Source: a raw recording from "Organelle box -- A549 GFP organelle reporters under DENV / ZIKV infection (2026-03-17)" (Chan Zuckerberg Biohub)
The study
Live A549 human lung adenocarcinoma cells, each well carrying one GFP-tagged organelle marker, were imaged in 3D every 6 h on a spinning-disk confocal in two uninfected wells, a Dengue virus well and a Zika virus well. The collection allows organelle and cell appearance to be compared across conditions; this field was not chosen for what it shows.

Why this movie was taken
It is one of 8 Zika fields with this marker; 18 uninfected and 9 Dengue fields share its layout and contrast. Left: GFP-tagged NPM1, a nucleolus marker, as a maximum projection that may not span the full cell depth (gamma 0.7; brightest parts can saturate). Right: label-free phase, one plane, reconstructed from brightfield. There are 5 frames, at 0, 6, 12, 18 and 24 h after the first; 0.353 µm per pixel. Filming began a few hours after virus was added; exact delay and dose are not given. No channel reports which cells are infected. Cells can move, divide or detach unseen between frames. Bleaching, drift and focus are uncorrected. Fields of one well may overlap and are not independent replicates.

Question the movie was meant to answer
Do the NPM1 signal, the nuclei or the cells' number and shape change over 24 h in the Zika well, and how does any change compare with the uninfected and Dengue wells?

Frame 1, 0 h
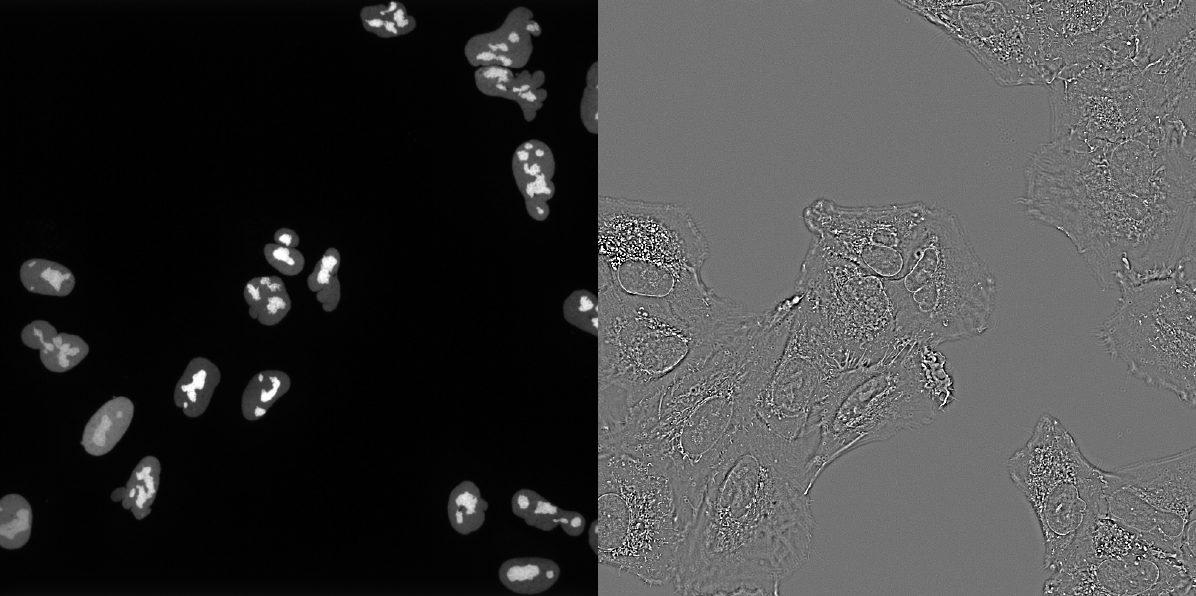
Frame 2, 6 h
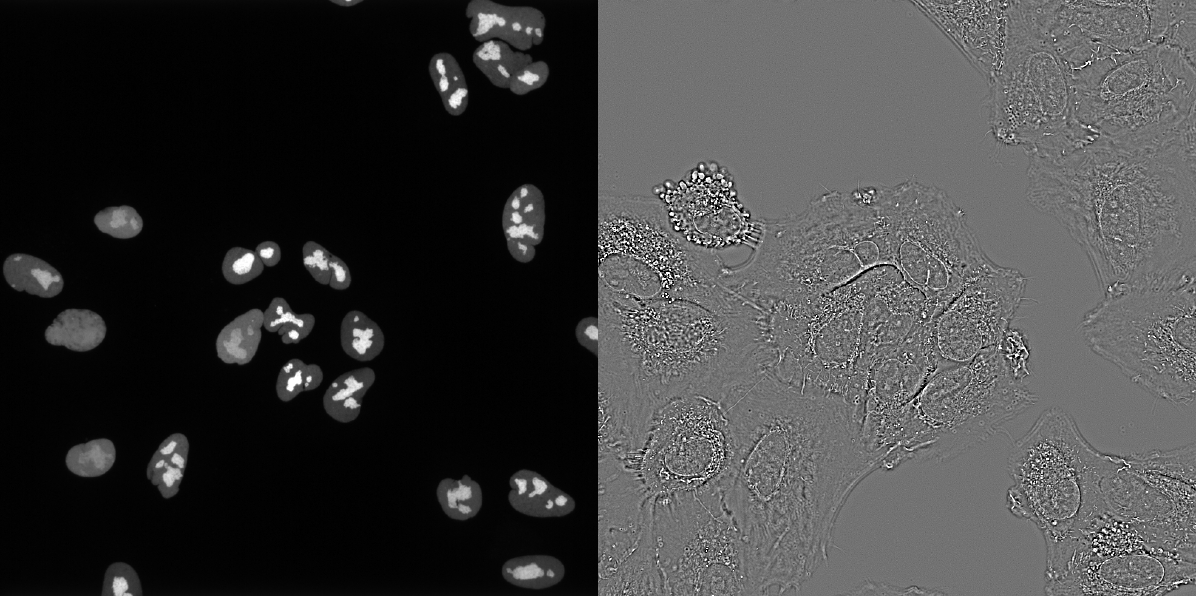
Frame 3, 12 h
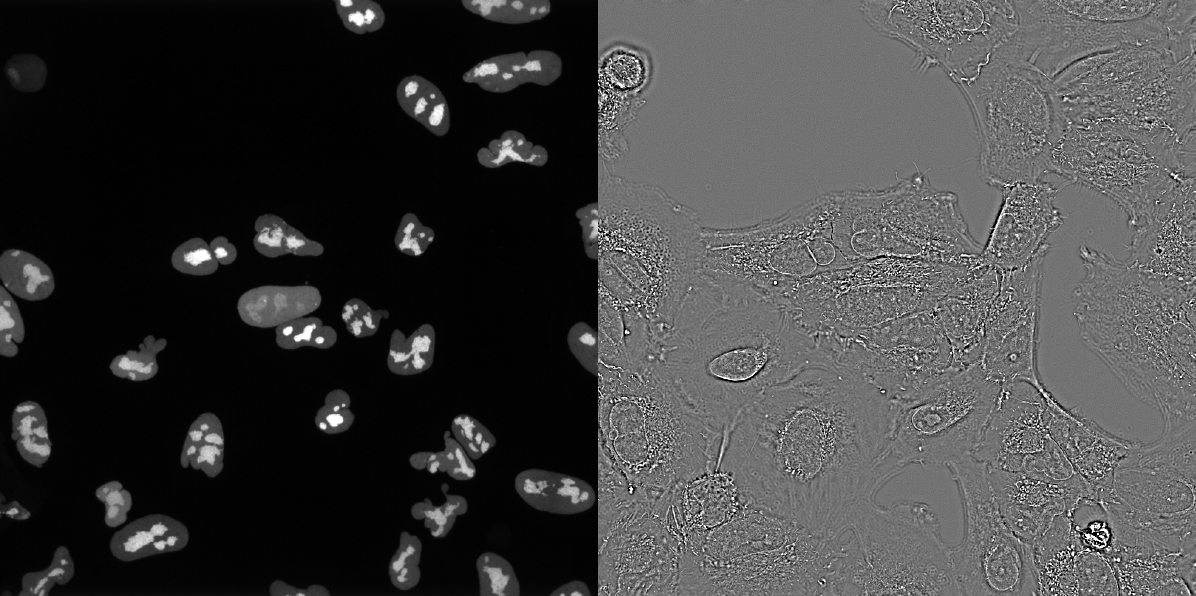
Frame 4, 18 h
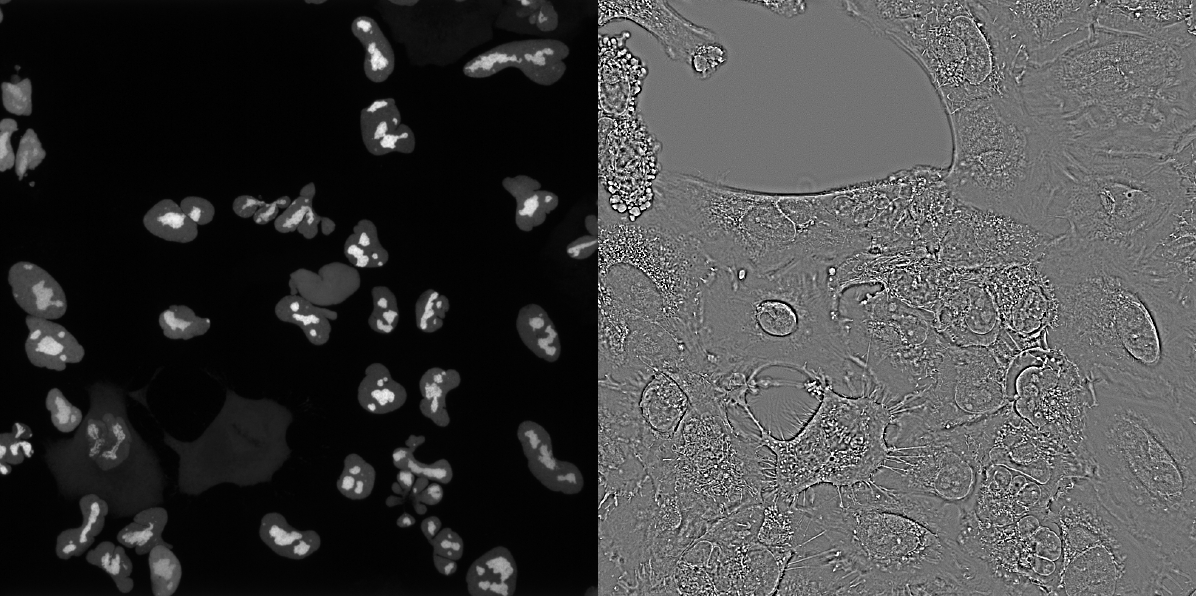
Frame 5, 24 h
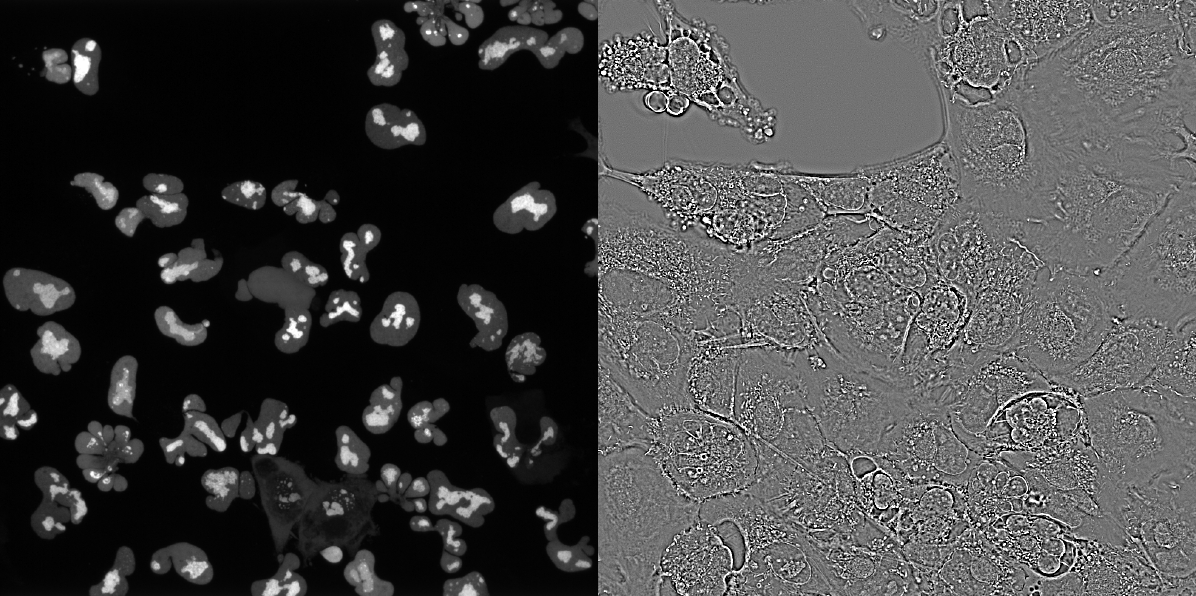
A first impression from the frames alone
Cells with cytoplasmic NPM1 are followed at their sites by flower-shaped multilobed nuclei. Frames: the left neighbour with cytoplasmic NPM1 and ragged nucleoli at 18 h is replaced at its site by a nucleus of radiating petals, several with their own NPM1 focus; lobed clusters also follow the diffuse top cell. Inference: mitotic slippage or failed segregation, with the envelope reforming around separate chromosome groups. Each petal nucleating an NPM1 body would suggest dispersed rDNA or ectopic NPM1 condensation.

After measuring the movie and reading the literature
Flower-shaped nuclei appear where mitotic-looking cells sat
In one Zika-well field, three of four cells whose nucleolar protein NPM1 had spilled into the cytoplasm were followed six hours later, at the same places, by single clusters of nuclear lobes, probably from divisions that failed to split; the same sequence was seen once in an uninfected well.

What cannot be tested comes first: with 6 h gaps and no DNA, lamin, centrosome or virus label, mitotic failure and any part played by Zika are inference. The most metaphase-like cell also went against the finding: no flower followed it, only lobed groups 13-15 µm away.

What is seen: in this field, 3 of 4 cells with NPM1 in the cytoplasm at 18 h are followed at their site, at 24 h, by a flower or many-lobed nuclear cluster. The left one becomes a ring of about ten petals, roughly half with NPM1 spots. Three of the four flowers lie 3.5-6.5 µm from such a site, which only 3 of 43 nuclear groups come within 12 µm of; none of 20,000 random draws matched. The flowers were picked after viewing, so this is optimistic, and ordinary nuclei also have a later nucleus at a median of 9 µm. The left cell's NPM1 is not halved (520 to 592, while ordinary nuclei rose 1.25-fold) and its flower is about twice the median area, though large ordinary nuclei overlap it. Another cell shows cytoplasmic NPM1 with an already lobed nucleus.

Controls narrow the claim. Over six movies, 3 of 19 automatically detected cytoplasmic-NPM1 objects are followed by one such cluster: two here, one in an uninfected well, none in the two other Zika fields or the Dengue field. A five-petal flower also sits in a second uninfected field. So this is something these A549 reporter cells do, not a Zika signature. Lobed groups are more frequent later in three Zika fields (52/225 against 14/163), but from one well, with touching nuclei counted and nuclei not independent.

I favour abnormal mitotic exit without clean division (about 60%); slippage, multipolar segregation and cytokinesis failure are inseparable. Interphase moulding is the main rival: the fourth flower lies 58 µm from any such cell and follows lobed nuclei without visible cytoplasmic NPM1, and Zika builds perinuclear tubulin cages. Maximum projection could merge overlapping nuclei or hide bridges; it inflates solidity counts but hardly makes a radial ring. Petal spots need only normal post-mitotic NPM1 bodies (established knowledge).

No paper accompanies the data. The nearest opened paper, PMC13672370, already shows slippage giving microtubule-deformed lobed nuclei; PMC5180086 shows Zika-linked mitotic failure in neural progenitors. What remains is an NPM1 view of petals in A549 and an untested possible excess in one Zika well.

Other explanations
1. Interphase deformation of an already lobed nucleus around a perinuclear centre (microtubule cage/viral factory): about 22% as sole cause, likelier as contributor. For: flower (e) follows lobed nuclei with no visible cytoplasmic NPM1; ZIKV builds a perinuclear tubulin cage (PMC10766649). Against: same forms in uninfected wells; 3 of 4 flowers at cytoplasmic-NPM1 sites. Not excluded: deformation after a failed mitosis.
2. Flowers moved in while the earlier cells left or divided normally: about 12%. For: crowded, moving cells; median nearest-nucleus distance 9 µm. Against: 3 of 4 flowers within 6.5 µm of a site that only 3 of 43 groups approach.
3. Stress, envelope rupture or early death releasing NPM1: about 4%. For: several of the 19 cytoplasmic-NPM1 objects are blebbing cells. Against: the main-movie cells are spread; flower (e) lasts 6 h.
4. Maximum projection of overlapping nuclei: about 2% for radial flowers (lobes also outlined in one phase plane for (e)), but real for automated solidity counts. Projection can hide thin bridges, so whether petals are connected is unknown.
NPM1 spots in petals: reforming prenucleolar bodies or ordinary rDNA-bearing chromosomes suffice; dispersed rDNA v ectopic condensation is untested.

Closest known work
NEAREST, PMC13672370 (opened in part): mitotic slippage, unlike cytokinesis failure or endoreplication, gives tetraploid single nuclei with microtubule-driven invaginations just after envelope reformation; live H2B in RPE-1, also BJ and HCT116. Same: failed division then lobed single nucleus. Differs: drug/degron-induced, no virus, no NPM1 in passages searched.
PMC5180086 (opened in part): ZIKV raises aberrant mitoses, micronuclei, extra centrosomes and polyploidy in human neural progenitors. Same: Zika, live, mitotic failure. Differs: cell type, H2B; no flower nuclei in passages read.
PMC10766649 (opened in part): ZIKV forms a perinuclear tubulin cage (Huh7); lower virus yield in SUN2-knockout A549. Supports rival 1; no multilobed nuclei in passages read.
PMC7072206 (opened in part): excess TPX2 and stable microtubules at mitotic exit give doughnut nuclei. Same: nucleus reforming around a centre. Differs: no virus.
PMC9093132 (not opened; abstract): ZIKV mitotic catastrophe in neural progenitors.
LEFT AS NEW: only the NPM1 appearance of the petals in A549, and an untested possible excess in one Zika well.

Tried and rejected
Automated radial-lobe counter: found two main-movie flowers at 18/24 h, missed the clear uninfected one and gave false positives, so not used for absence. First whole-cell NPM1 sum (805) included neighbours; replaced by a masked 520. Phase drift estimate had correlation near 0, so drift is unmeasured. First site table was hand-picked; replaced by automatic detection. Rejected: that the metaphase cell became a flower; Zika specificity; need for dispersed rDNA or ectopic condensation. A folder other9 that I did not open was present and left unused. Four listed movies not opened (limit 5).

